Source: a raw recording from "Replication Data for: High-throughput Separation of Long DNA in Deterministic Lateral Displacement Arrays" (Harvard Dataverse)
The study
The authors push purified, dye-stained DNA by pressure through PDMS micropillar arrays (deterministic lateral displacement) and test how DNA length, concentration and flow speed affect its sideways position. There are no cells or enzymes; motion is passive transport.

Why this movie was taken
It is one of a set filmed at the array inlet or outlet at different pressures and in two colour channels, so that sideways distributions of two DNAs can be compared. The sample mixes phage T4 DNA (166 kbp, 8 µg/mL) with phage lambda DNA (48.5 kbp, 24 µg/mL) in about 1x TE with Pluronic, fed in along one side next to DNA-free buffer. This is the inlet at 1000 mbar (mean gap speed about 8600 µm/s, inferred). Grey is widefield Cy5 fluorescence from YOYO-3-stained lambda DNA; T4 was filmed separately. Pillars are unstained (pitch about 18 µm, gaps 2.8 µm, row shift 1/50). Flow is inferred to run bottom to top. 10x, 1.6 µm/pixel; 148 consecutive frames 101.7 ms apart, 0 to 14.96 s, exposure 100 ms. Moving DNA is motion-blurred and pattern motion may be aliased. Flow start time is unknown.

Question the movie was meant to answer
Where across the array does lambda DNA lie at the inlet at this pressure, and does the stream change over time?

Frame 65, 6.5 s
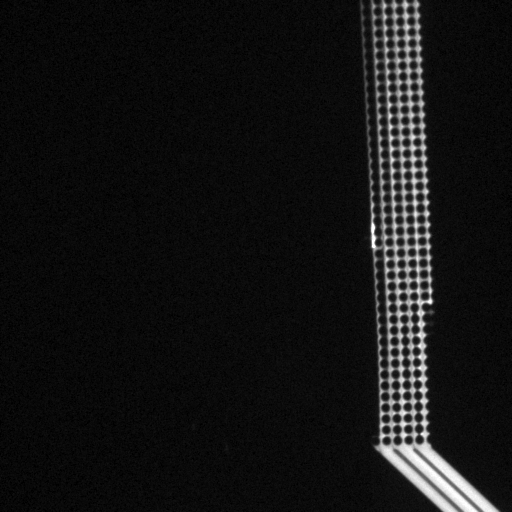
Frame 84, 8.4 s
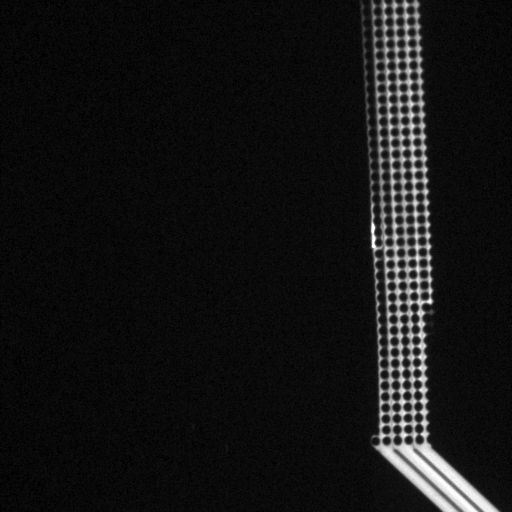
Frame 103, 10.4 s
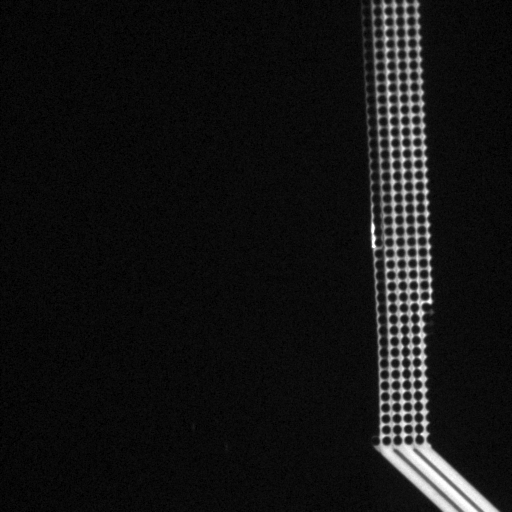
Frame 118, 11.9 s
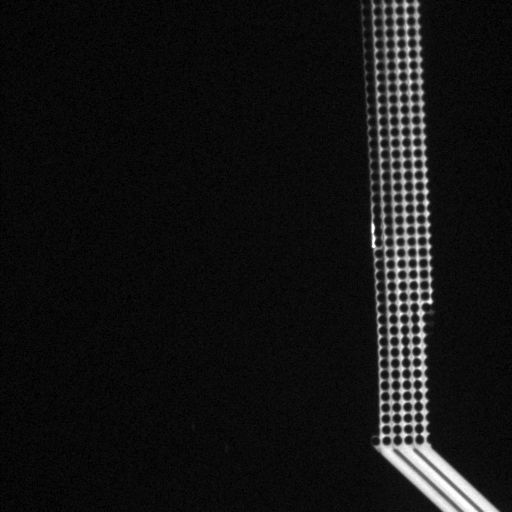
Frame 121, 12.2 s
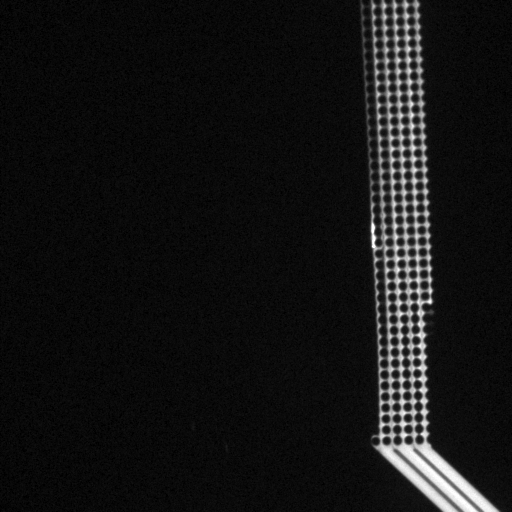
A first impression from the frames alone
Dense lambda stretches travel several times slower than the DNA, far from the caught clump. Frames: a bright stretch moves down this lane from 9.3 to 9.7 s at about four or five rows per frame (about 0.8 mm/s), and a weaker one moves at roughly 0.5 mm/s at 6.0-6.5 s. The aggregate at 3.6-3.9 s moved at about 3 mm/s. At 9.4 s the brightest part looks compact. With a 100 ms exposure, anything riding at 3 mm/s would smear over about 17 rows, so a stretch shorter than that cannot be moving with the flow, whatever the frame aliasing. Inference: a slow concentration wave that molecules pass through, or transient retention and release near pillars. Elastic waves are reported for lambda well above overlap (the 400 µg/mL work cited in the summary); here the total is 32 µg/mL, probably below overlap even counting T4, so waves at this dilution would be notable. This lane lies several columns from the clump, which weakens the clump as the cause.

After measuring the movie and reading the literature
A short DNA burst, not a crawling clump
In one of the two events flagged, a bright stretch of DNA that seemed to crawl through a pillar array looks more like extra DNA entering one lane near one place for about a third of a second and then leaving at roughly that lane's usual speed, although a slowly moving rear part is not ruled out.

The tests that would settle the cause (dilute DNA, tracer beads, millisecond exposures) cannot be run on these movies, and one of the two flagged events does not support my reading.

Lambda DNA runs up six lanes between pillars. The first reader saw a bright stretch crawl up the second lane from the wall in frames 92-96 and, because an aggregate moved at 3 mm/s, argued that it could not be riding the flow.

The brightening is real: 15-25%, where the lane normally varies by 5.5%. A compact body crawling along is not what the pixels show. It is five rows long only in frame 92 and 18 rows long in the next. Total extra light triples between them, while little arrives from upstream. A fixed source lasting 0.35 s, with DNA leaving at 1.8 mm/s, fits much better than a rigid packet (R2 0.652 against 0.433, one more parameter). Implanted slow packets did not give that gap. However, a source drifting at 0.6 mm/s fits slightly better still (0.678), and a comet with a slow rear is close (0.621). Something slow at the rear is therefore possible. The weaker event, frames 60-65, slightly prefers a rigid packet and is undecided.

The yardstick was too fast. Ordinary fluctuations here move at 1.1-2.2 mm/s, about 1.7 in this lane. The aggregate, in another lane, was among the fastest things in view.

The firmest result concerns where unsteadiness grows. In lanes 1-4, fluctuation is 1.5-4.3 times stronger downstream than upstream in 16 of 16 lanes of the four movies at 1000 and 3000 mbar, and not in any of four lanes of the single 200 mbar movie. Midpoints lie about 13-20 rows in, but the rise takes 3-12 rows, and only 13 of 30 strong events fit a start there. Motion blur changes absolute fluctuation between pressures; the ratios are within movies. A new wall column and caught DNA lie close by, so geometry may set the place. The source of the extra DNA is unseen: neighbouring lanes show no matching loss at zero lag.

The raw recording is complete, but 100 ms exposures and depth-summed images hide fast and layered motion, so slow DNA near floor or ceiling could contribute.

The source paper already reports instability in this sample's stream, pulses at the inlet for concentrated T4, and stability at low speed, and blames entanglement and elasticity. Nearby papers report a start-up distance and DNA build-up and release at 400 µg/mL. What remains is a local, near-overlap instance of a known kind; its elastic cause is inferred.

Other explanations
1. Slow rear part or slowly drifting source shedding into faster flow. For: drifting source 0.678, comet 0.621 against 0.652 fixed. Against: 8 of 8 comet implants favoured comet, the real event does not. About 30%.
2. Rigid packet or wave moving at about 0.8 mm/s. Against: 0.433 vs 0.652, growing excess, implants. For: the weaker event prefers rigid by 0.02 over comet. About 7% for frames 92-96.
3. Retention and release in slow zones between pillars (a possible cause of the source). For: frame 92 patches sit in the row slots at y 225-258. Against: total excess triples in the next frame. About 30% as the cause.
4. Array geometry or caught DNA: a new column opens at the wall near y 300, a clump sits in lane 0 at y 222-250. For: onset midpoints lie at y 220-300 in all four faster movies. Against: same device geometry at 200 mbar shows no rise, though caught clumps differ there. May set the place; about 35%, not exclusive.
5. Ordinary spread of DNA speeds with depth and near walls. Widefield images sum depth, so it cannot be removed; contributes, about 30%.
6. Aliasing of unrelated fast packets: rear edges 43-63 px wide in frames 92-94 argue against a 180 px smear, but 135 and 83 px in frames 95-96 do not. About 8%.
7. Camera, drift, splice: no sign. Under 2%.

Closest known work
Nearest: PMC9611613 (source, opened): same sample and device, stream instability and inlet pulses with speed; lacks lane speeds, onset row and this event. PMC10603618 (opened): waves in 400 µg/mL lambda in triangular-pillar arrays, DNA accumulating in vortices that mix and vanish before a wave, compared there to dead-zone washing; near-inlet instabilities blamed on the channel-to-array transition. Differs in concentration and pillar shape. PMC10893274 (opened in part): 400 µg/mL (C/C* about 4), waves do not start at once and have a start-up distance; says waves interfere with DLD sorting. Differs in concentration and array. PMC6368571 (abstract only): elastic waves between two obstacles. Left as new: only the lane-scale, near-overlap numbers.

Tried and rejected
Rigid, fixed source, comet and drifting source fits and two sets of implants. Census of 30 strong events in lambda and T4 at 1000 mbar: source above rigid in 22, tied in 5, rigid better in 3, but source has one more parameter and R2 is only 0.17-0.73; fitted start rows fall at y 235-315 in just 13 of 30, so a common fixed origin for bursts is not shown; 3 of 30 had source speed at or below 76 px/frame. Zero-lag neighbour anticorrelation not found. Line-integral speed spectrum too flat at 1000 mbar. My earlier wording that onset occurs over a few rows at an unchanged place is withdrawn: 20-80% widths are 30-130 px (3-12 rows) and midpoints span y 220-300. A half-frame camera boundary near y 256 was considered; the lack of a rise at 200 mbar and differing lane midpoints argue against it. First script failed on import. Gamma undone assuming 0.7, so percentages are approximate.

